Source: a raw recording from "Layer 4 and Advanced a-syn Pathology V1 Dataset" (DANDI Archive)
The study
The authors injected alpha-synuclein preformed fibrils, which seed Lewy-like aggregates, into mouse primary visual cortex (V1) and imaged neuronal calcium there in vivo, in layer 4 at 3-6 months after injection and in another mouse line at a more advanced stage.

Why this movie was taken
It is one of many runs collected to follow V1 activity over time; this one is a spontaneous activity run at 6 months in a live Scnn1a-Cre:GCaMP8s mouse. The file does not say whether the mouse got fibrils or was a control. Two-photon imaging of GCaMP8s, targeted mainly to layer 4 excitatory neurons; it brightens when they fire and does not label aggregates. Left: fluorescence, fixed contrast. Right: same field, dF/F against each pixel's 30th percentile in this clip, black 0% to white +135%; fine speckle is noise and embossed edges are tissue motion. Raw rate 10 Hz, 4 raw frames averaged per movie frame (about 0.4 s each), so fast events are blurred. The clip is 59.6 s cut from a longer run (raw frames 450-1049 of 3000), rigidly aligned and smoothed; bleaching not corrected. No scale; orientation may be rotated or mirrored. No stimulus times are given.

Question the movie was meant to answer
Which cells in the field change brightness during spontaneous activity, when, and are the changes separate or shared between cells?

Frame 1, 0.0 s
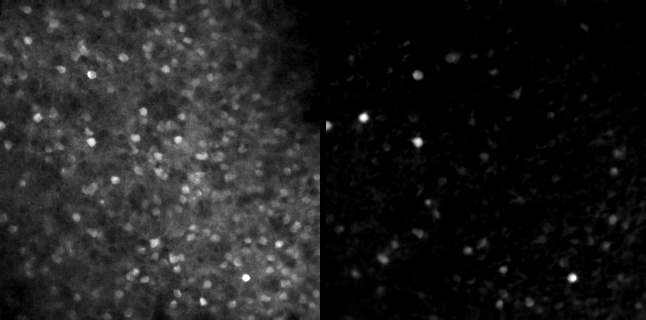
The tissue is primary visual cortex in a live mouse, where layer 4 excitatory neurons take in thalamic visual input and excite one another and the layers above. Their small, round, densely packed cell bodies carry GCaMP8s, and the haze between them is probably mostly labelled dendrites and axons. Dark gaps are likely unlabelled cells or vessels. When a neuron fires, calcium enters through voltage-gated channels and GCaMP8s brightens, then fades over hundreds of milliseconds as calcium is cleared, so a 0.4 s frame reports bursts better than single spikes. With no stimulus intended, the run asks how recurrent input, thalamic drive and arousal recruit these cells. Aggregates are not labelled, and this mouse's fibril status is unknown.

At the start the network is sparsely active. A handful of scattered neurons stand far above their own baselines, a few more are modestly raised, and most sit near rest. The strongly active cells are separated by quiet neighbours, which argues against a field-wide event at this instant, though one frame cannot show whether they share timing. Several somata bright in raw fluorescence show almost no dF/F, so their brightness probably reflects indicator level or steady resting calcium rather than a current rise above baseline.

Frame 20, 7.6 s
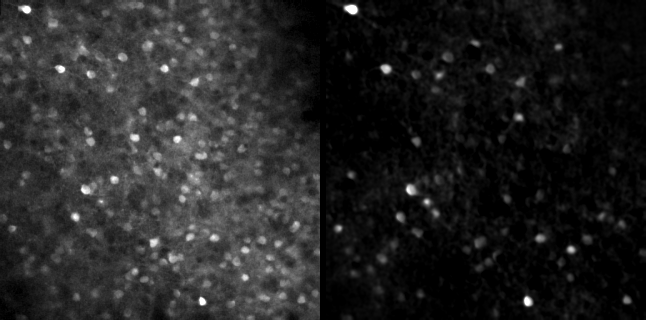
Activity passes from one small set of neurons to another, each on its own schedule, so the sparse firing is a turnover rather than one shared burst. The cells strongest at the start subside at different times. One is already fading by 1.2 s; another stays high until about 2.4 s, then sinks over several seconds. That is slower than GCaMP8s should decay after a brief burst, so its firing probably tapered off rather than stopped.

Replacements also arrive staggered. A neuron near the bottom edge is moderately raised from 0.4 s, then steps up at 4.0 s and stays high to the end, suggesting a switch to stronger sustained firing. The upper-left corner cell rises at 4.0 s, dips, then surges by 6.4 s, like two bouts. A left-of-centre cell climbs from about 5.6 s, while one in the upper left flares only by 7.6 s.

A faint mesh of dF/F between somata comes in pulses. It rises by 2.8 s, is gone at 3.6 s, spreads most widely at 4.4 s and is gone again by 5.6 s. Such broad, brief pulses could be shared input to dendrites and axons, perhaps with arousal. Tissue motion blurs the 2.8 s pulse, but the larger one at 4.4 s is sharp.

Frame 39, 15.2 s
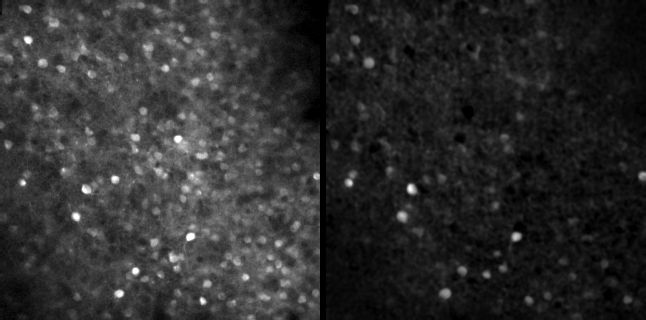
The network passes its activity to a largely different set of neurons, with a shared modulation beneath the individual schedules. Many scattered cells and the mesh between them are raised together at 8.8 s. Both have largely subsided by 11.2 s, and the mesh returns at 12.0-12.4 s before falling again by 13.2 s. Common input or arousal may rise and fall this way. The tissue moves at 9.6-10.8 s and again at 12.0 s, when resting cells blur, so small changes in those frames are uncertain.

Individual timing still dominates. The upper-left corner cell fades from about 9.6 to 12.8 s, while one near the bottom edge flares at 10.0 s and has lost more than half of its signal by 11.2 s, like a short burst; it is still visible once the tissue is sharp again, so blur did not create it. Its long-active neighbour below dips during the blur, rises again by 12.8 s, then fades. Of two neighbouring cells left of centre, one falls nearly silent at 11.2 s and returns by 14.0 s, while the other stays active then. A lower-central cell builds from 11.2 s to 15.2 s, when a thin process, probably a dendrite, shows beside it.

Streaked mesh at 14.0 s suggests motion; the more even haze at 15.2 s is probably neuropil input.

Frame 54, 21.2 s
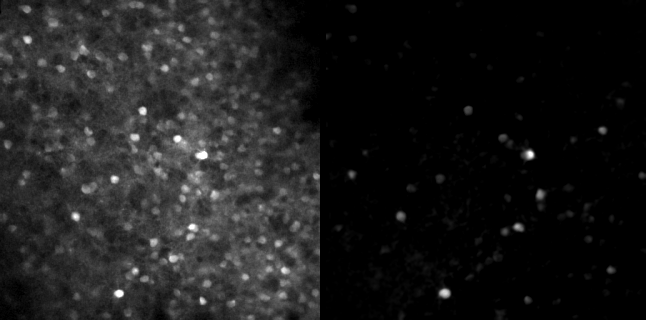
The active set turns over again, and the neuropil signal falls with part of it. The haze, still raised at 16.0 s, drops by 17.2 s as an upper-left neuron a short way in from the corner, not the corner cell of the earlier bouts, nearly disappears and the lower-central cell weakens. That timing fits loss of shared input, with GCaMP8s clearing soon after firing slows. A focal shift is a poor explanation, because the resting cells keep their pattern and sharpness as the light falls; embossed edges at 18.4-20.0 s show sideways motion. The haze recovers by 20.4 s and collapses again by 21.2 s.

The cells still differ. Of the pair left of centre, the upper fades steadily while the lower remains active. The upper-left neuron returns at 19.2-20.4 s, then falls quiet. Two central cells that were dark at 15.2 s, below baselines set over the whole clip, emerge at different times, one by 17.2 s and the other by 19.2 s. A nearby neuron climbs from 19.2 s to become the strongest at 21.2 s, probably through repeated spiking. The lower-central cell has yielded to its close neighbour. With the haze now minimal, these isolated somata are unlikely to be neuropil contamination.

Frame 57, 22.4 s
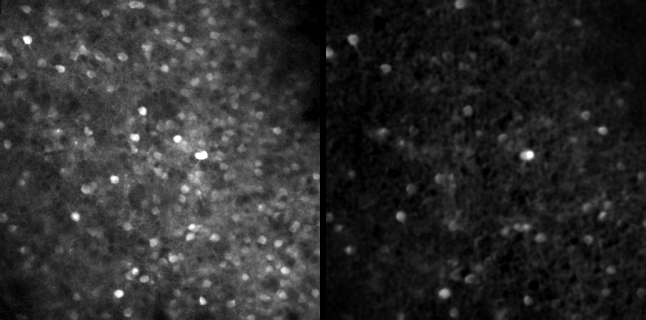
The neuropil signal returns as another group of neurons joins in, so shared drive may be rising again after the quiet at 21.2 s. The haze, nearly absent then, builds over about a second, mostly in the last step, and by 22.4 s reaches most of the field. Its breadth fits synaptic input and spiking spread through many dendrites and axons, perhaps with arousal. Resting cells stay as sharp as before, so a change of focus is an unlikely cause, although embossed edges show some sideways motion.

The somata do not simply follow the haze. Another upper-left neuron, closer to the corner than the one active at 20 s, rises from 22.0 s, as do several to the lower right, and one at the upper edge follows at 22.4 s. The central neuron stays strongest throughout, consistent with continued firing. Its immediate neighbour brightens beside it, probably through its own firing. Below them, a cell active at 21.2 s fades steadily to near the level of the haze by 22.4 s, as GCaMP8s would after a burst ends.

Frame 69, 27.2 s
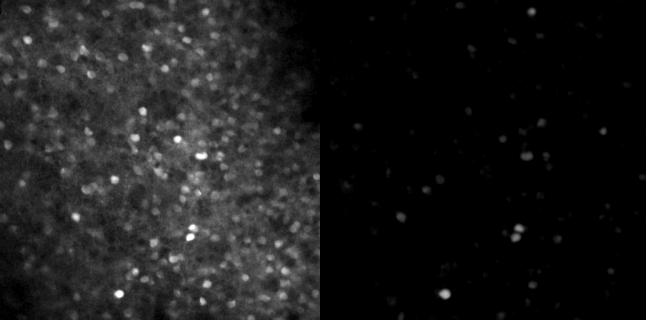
The network's shared signal collapses after about 24.8 s, leaving a few separately timed neurons active. The neuropil haze is nearly gone by 25.6 s, returns as a short pulse at 26.0-26.4 s and by 27.2 s is below baseline almost everywhere. Reduced recurrent input or arousal could cause these falls. Edges look embossed at 26.4 s, so the tissue moved sideways, but the whole field brightened then, which sideways motion alone would not do. Resting cells stay sharp at 27.2 s, so loss of focus is unlikely.

The cells peak in sequence. The upper-left neuron near the corner surges at 23.2 s, with a thin process probably its dendrite, and fades from 24.0 s. The central pair stays high through 24.8 s, then declines over more than two seconds, suggesting tapering firing. A lower-central neuron peaks near 24.0 s; its touching neighbour joins by 25.6 s, and both outlast the haze. A top-edge neuron joins at 26.0-26.4 s, while one near the bottom strengthens by 26.8 s and remains strongest at 27.2 s. Their persistence without neuropil supports somatic firing of their own.

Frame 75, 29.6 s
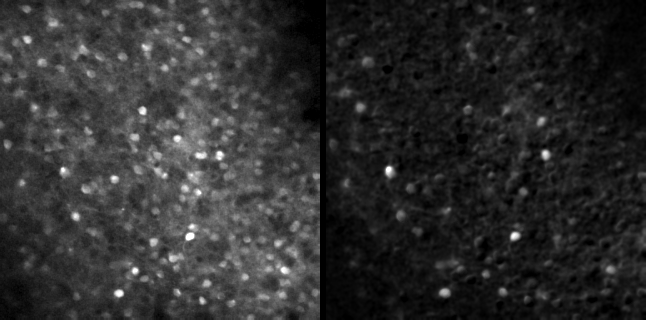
The network recruits a new set of neurons one after another, while the shared neuropil signal recovers from its low at 27.2 s in two pulses. The haze is broad at 28.0 s, eases by 28.4-28.8 s and at 29.6 s is among its strongest so far, as expected if common drive waxes and wanes. A neuron just right of the central pair jumps from faint to very bright between 27.6 and 28.0 s, as expected for a high-frequency burst, then stays high for over a second, probably through continued firing, and dims by 29.6 s. The cell above it also rises by 28.0 s but less strongly, and the diffuse signal around them could be local dendrites and axons or out-of-focus cells. A neuron left of centre appears by 28.4-28.8 s, holds at a moderate level, then surges at 29.6 s, suggesting intensified firing.

The lower-central touching cells separate: the upper fades while the lower remains active, so touching does not impose common timing. The long-active bottom neuron also weakens by 29.6 s. Thin processes visible then, one beneath the lower-central cell, are probably neurites, but strong embossing means tissue motion may exaggerate them.

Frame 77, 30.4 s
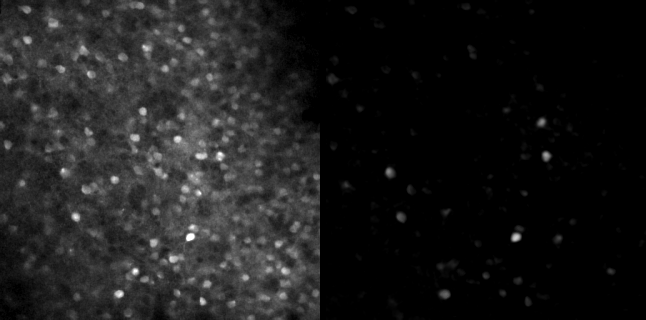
The shared neuropil signal collapses again within 0.8 s, leaving a small set of layer 4 neurons above baseline. The haze fades at 30.0 s and is at or below baseline almost everywhere by 30.4 s, as the whole field loses nearly a fifth of its light. Reduced recurrent input or arousal could do this. Resting cells keep their pattern and stay sharp through the fall, which speaks against a focal shift as the main cause.

The left-of-centre neuron drops at 30.0 s and again at 30.4 s, as expected when a short burst ends and calcium clears, although motion may have exaggerated its 29.6 s peak. The cell below it declines more slowly and stays visible at 30.4 s once the background has gone, so it probably keeps firing weakly. The lower-central neuron stays strongest and two right-of-centre cells persist, probably through continued spiking. Several upper-left cells lose their signal with the haze, so the loss is partly shared while the survivors keep separate courses.

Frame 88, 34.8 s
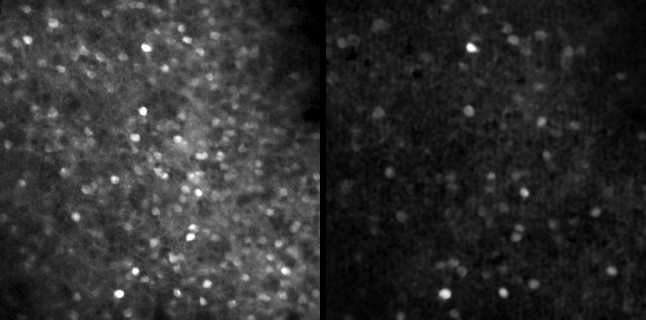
The network recruits a local group near the upper edge while earlier active cells wind down. One neuron there, near baseline at 30.4 s, rises by 31.2 s, is strong by 31.6 s, peaks near 34.0 s and is still very bright at 34.8 s. Because GCaMP8s clears much faster, it was probably spiking repeatedly for seconds. Thin processes, probably its dendrites, reach toward two neighbours, but contact cannot be judged. The lower-left neighbour rises with it and fades after 33.2 s; the other appears by 32.8 s and is almost gone by 34.0 s. This fits partly shared drive with separate firing durations.

The lower-central neuron weakens from 32.0 s, and the brighter right-of-centre cell after 32.0 s. By 34.0 s the bottom neuron surges again and another bottom cell joins it, while a central neuron rises through 34.8 s.

The haze falls at 32.8 s, then broadens by 34.8 s to one of its strongest levels, perhaps as common input returns. Dark spots within it are probably resting labelled cells that do not join. Slight blur at 34.8 s softens the fine processes, so their disappearance need not mean that dendritic calcium fell.

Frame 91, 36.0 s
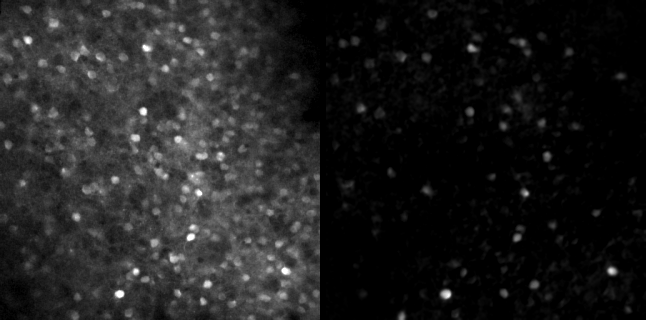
The network loses its shared neuropil signal again while scattered layer 4 neurons continue on separate courses. The haze is still broad at 35.2 s, weakens by 35.6 s and is at or below baseline almost everywhere by 36.0 s. Common input or arousal may have fallen. Resting cells keep the same pattern and sharpness, so the broad dimming of raw fluorescence is unlikely to be mainly a change of focus.

The bright upper-edge neuron declines across the interval, as if its long firing bout is tapering off. A bottom cell fades after 35.2 s, whereas its strongly active neighbour persists and a lower-right neuron strengthens by 35.2 s and holds through the haze's collapse, consistent with continued spiking. A right-of-centre cell climbs to about 35.6 s and then eases.

The bottom neuron and a central cell both dip at 35.2 s and recover; motion could explain this as well as a pause in firing. A diffuse patch surviving above right of centre may be local neurites or an out-of-focus active cell.

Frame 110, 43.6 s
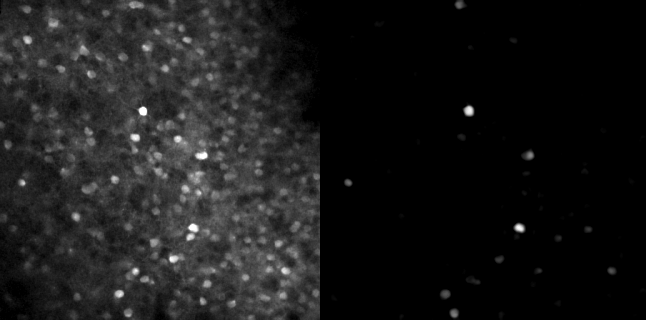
After lulls at 37.6-38.0 and 40.0 s, with one haze pulse between them, five widely spaced layer 4 neurons jump to high levels within about a second. Before this, activity passes through the upper left: one cell flares at 37.2 s and two near the corner at 38.4 s, all much weaker by 40.0 s, like short bouts. The bottom-edge neuron behaves differently. It climbs from about 37.2 s, peaks near 38.8 s and stays well raised through 42.8 s, probably by repeated spiking.

The central and lower-central neurons, already moderately raised at 39.6 s, step up at 40.8 s. One of the earlier central pair and a left-edge neuron follow by 41.2 s as the bottom neuron rebounds. Common or recurrent drive could align them, but cells here start often enough that such a cluster could be chance.

Their endings differ. The central and lower-central cells stay bright through 43.6 s, while the left-edge, paired and bottom cells weaken. In the touching lower-central pair, the upper cell now dominates, reversing the earlier order and supporting separate firing. A thin process, probably a dendrite, extends from it at 41.2 s.

The haze peaks at 42.0 s, is gone by 42.8 s and is deeply low at 43.6 s; the surviving somata show local firing.

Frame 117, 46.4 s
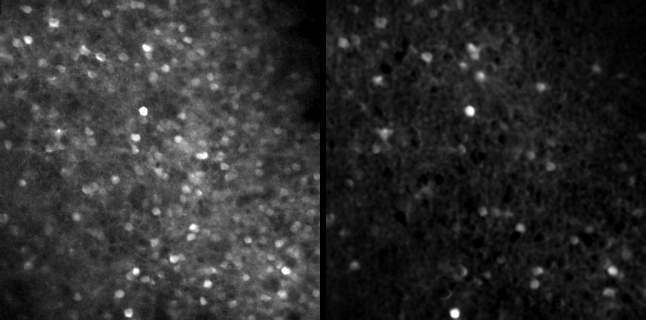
The network re-engages a local group near the upper edge, then reaches a broad rise at 46.4 s. The upper-edge neuron and its lower-left neighbour, the pair that rose together from 31 s, reappear together at 44.0 s. The upper cell surges at 44.4 s with thin processes, likely dendrites, while the neighbour fades by 45.6 s. Both rise again at 46.4 s. This repeat pairing supports shared input, with separate durations. A cell up-left of the lower-central pair flares only at 44.4 s and then decays, like a brief burst.

The bottom-edge neuron climbs again from 44.0 s and is very bright from 45.2 s. The central neuron stays bright throughout, as expected with continued spiking. The lower-central and left-edge cells wind down, while a lower-right neuron strengthens by 46.4 s.

The haze spreads from 46.0 s as several upper-left cells emerge, including one with tapering processes. Common input could do this. The dark holes that appear in the haze are mostly labelled cells sitting near their own resting level, so they are better read as neurons that did not join than as cells that left focus.

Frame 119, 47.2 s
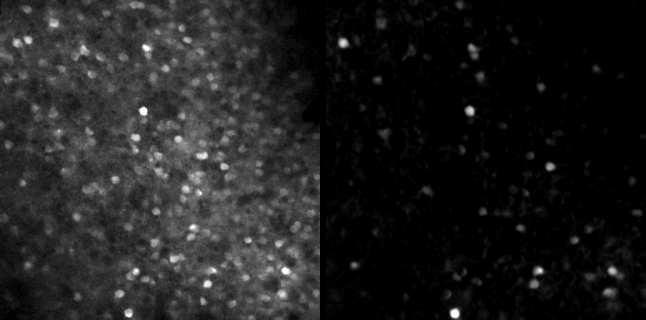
The network loses its shared neuropil signal within about 0.4 s, while two well-separated layer 4 neurons that rose with it stay on. An upper-left neuron near the corner and a right-of-centre neuron are both rising by 46.4 s, when the haze spreads, peak at 46.8 s and remain bright at 47.2 s after the haze has fallen to or below baseline. More than a dozen cells rise in the second or so to 46.8 s, a larger group than independent timing should produce, so shared recruitment is likely here, with each cell then ending on its own schedule. A lower-right neuron is still strengthening at 47.2 s.

The bottom-edge neuron remains strongest, and the central neuron drops by about a third as the haze goes but stays raised, consistent with repeated spiking. Several upper-left cells that emerged at 46.4 s fade instead. One loses nearly half by 46.8 s, before the haze collapses, while the cell with tapering processes declines gradually but keeps some signal. The upper-edge neuron's lower-left partner also goes with the haze.

Reduced recurrent input or arousal could remove the haze. Streaking at 46.8 s shows motion, but resting cells are as sharp after the fall as before, so a focal shift is an unlikely cause.

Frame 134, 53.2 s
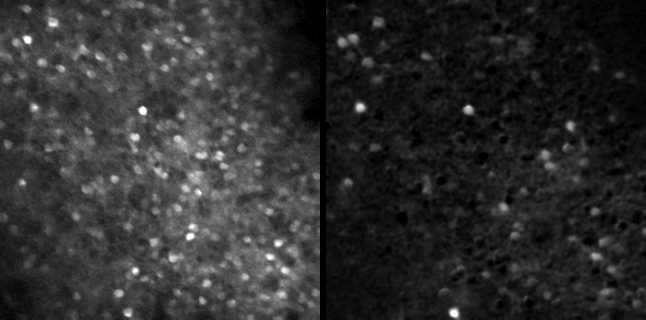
The network keeps turning over around two neurons that hold their activity. The bottom-edge neuron stays strong throughout and the central one is lower at 48.0 s but recovers by 49.2 s, so both are probably spiking repeatedly. The two cells that peaked together at 46.8 s decline at different rates: the upper-left neuron has lost more than half its signal by 48.0 s, while the right-of-centre one holds until then and drops by 48.4 s, when the two are similarly low. Endings under a second apart neither support nor exclude a shared driver.

By 49.2 s a lower-right neuron flares with a thin process, probably a dendrite, then declines over seconds beside a steadier neighbour. A left-side cell flares then too, is faint by 51.2 s and surges again by 53.2 s, like two bouts. The right-of-centre neuron returns by 50.4 s with its upper neighbour, and they stay raised together, consistent with common input.

The haze rises by 49.2 s, peaks at 50.0 s, vanishes by 50.8 s and returns from 52.0 s, while several of these somata persist. Shared input or arousal may fluctuate. Blur and embossing at 53.2 s show motion, so newcomers in that frame are less certain.

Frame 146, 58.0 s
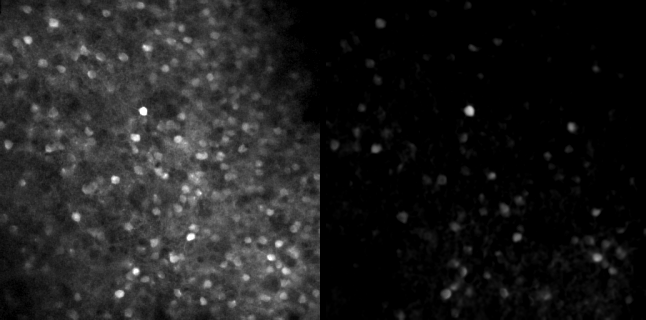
The network keeps handing activity between layer 4 neurons, and its long-firing bottom-edge cell finally drops out. That neuron is still bright at 54.0 s, weakens stepwise from 54.8 s and is essentially gone by 58.0 s, while a nearby bottom cell rises by 56.4 s. A decline this slow suggests tapering firing, since GCaMP8s alone would clear faster. The central neuron dips at 54.0 s, recovers by 55.6 s and ends strongest, so the two long-active cells were not locked together.

Elsewhere, an upper-edge cell flares at 54.8 s and fades over the next second or so, like a short bout. The left-side neuron fades from 55.2 s and is faint by 56.0 s, after cells below it have become active. The right-of-centre pair diverges: its upper member outlasts the lower, so any common input did not fix their durations.

The haze collapses from 57.2 to 58.0 s, leaving mesh mainly near the bottom. Shared input may have fallen. Motion blurs the tissue at 57.2 s, but it is sharp again by 58.0 s, so the low level afterwards is unlikely to be loss of focus.

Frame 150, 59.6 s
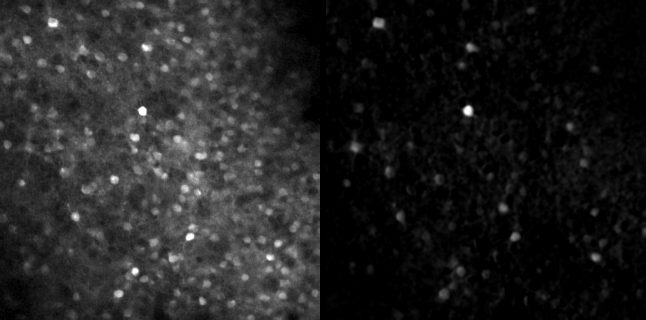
The network sinks into one of its quietest spells and then begins to re-engage as the clip ends. From 58.0 to 59.2 s the remaining bottom mesh vanishes and most active somata weaken together, including the right-of-centre and bottom cells. This fits falling common input; resting cells stay as sharp as before, so focal drift is a poor explanation. The central neuron stays strongest and steady, and the lower-central and lower-right cells persist, so some layer 4 cells probably keep spiking without the shared signal.

A left-side neuron emerges at 59.2 s, before the haze, and by 59.6 s shows radiating processes, probably dendrites. At 59.6 s the central neuron surges, and an upper-left and the upper-edge neuron jump, as the haze partly returns, consistent with renewed shared drive. However, the upper-left cell's outline is distorted and the mesh streaked, so sideways motion may add to this rise.

Across the clip, then, neurons kept largely separate onsets and durations over a fluctuating shared signal that motion blurs at moments but does not readily explain.

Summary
Layer 4 excitatory neurons in V1 receive thalamic input and excite one another, and GCaMP8s brightens as their spiking admits calcium. Without an intended stimulus, this network stayed sparsely active and kept changing its active set: on average about 9% of some 140 tracked cells stood more than 50% above baseline. The neurons strongest at 0.0 s were not the strongest later. An adjacent central pair dominated at 22.4 s and tapered after 24.8 s. An upper-edge neuron climbed from 31.2 s and was still very bright at 34.8 s. A bottom-edge neuron became active from about 37 s, was strongest from 45 to 54 s, then dropped out. An upper-central neuron stepped up at 40.8 s and stayed raised, with dips, to end strongest at 59.6 s. Beneath these courses a neuropil haze came in brief pulses, with lows near 5.6, 11.2, 17.6, 21.2, 27.2, 30.4, 36.4-38.0, 40.0, 43.6, 48.4, 51.2 and 59.2 s. Resting cells stayed equally sharp in these lows, so defocus is unlikely; synaptic drive or arousal may underlie them, but neither was measured.

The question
Largely answered for which cells change and when: most of the tracked cells rise at some time, over 50 of them by more than 80%. Most strong changes are separate. The active sets largely differ at 0.0, 22.4, 34.8, 46.4 and 59.6 s, touching lower-central cells reverse order between 29.6 and 43.6 s, and cells end at different times even when they start together. A weaker shared part exists: after local neuropil is subtracted, frame-to-frame changes still correlate slightly between cells (mean about 0.10, near zero when traces are shifted in time). The best cases are the 14 or so cells rising by 46.8 s, more than chance, and the upper-edge pair; the spaced onsets near 41 s are within chance. Imperfect neuropil subtraction could add to this. Tissue blur at 2.8, 9.6-10.8, 12.0, 53.2 and 57.2 s makes changes there less certain. Dark holes in the haze are mostly resting cells that did not join it. Frames of 0.4 s cannot resolve spike synchrony, and nothing here reveals fibril status or an effect of pathology.

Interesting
1. Some neurons stay raised for many seconds (bottom-edge, about 37-56 s with one dip; upper-central, from 40.8 s to the end). Repeated spiking is likely; slowed calcium clearance is possible. Confidence is high for the persistence, low for its cause. Fit decays at the full 10 Hz, record cell-attached, and compare fibril and control mice.

2. The upper-edge neuron and its lower-left neighbour rise together from about 31 s, at 44.0 s and at 46.4 s, and the neighbour fades first. Their frame-to-frame changes correlate at 0.69, beyond any time-shifted match, and each is the other's best partner. They could share input yet differ in excitability. Confidence is fairly high for the pairing, low for its cause. Repeat over the whole run, then use paired recordings or single-cell stimulation.

3. The haze collapses repeatedly, at irregular intervals of roughly 2-8 s, sometimes within 0.4-0.8 s. More cells are active when it is high. In V1 layer 2/3, neuropil fluctuations independent of the stimulus are coherent over at least 200 µm and depend on brain state [PMC5519560], so a cortical state signal is plausible. Fluctuations in illumination or blood volume remain possible. Confidence is high that it recurs, moderate that it is neural. Record pupil, running and breathing, with a calcium-insensitive label.

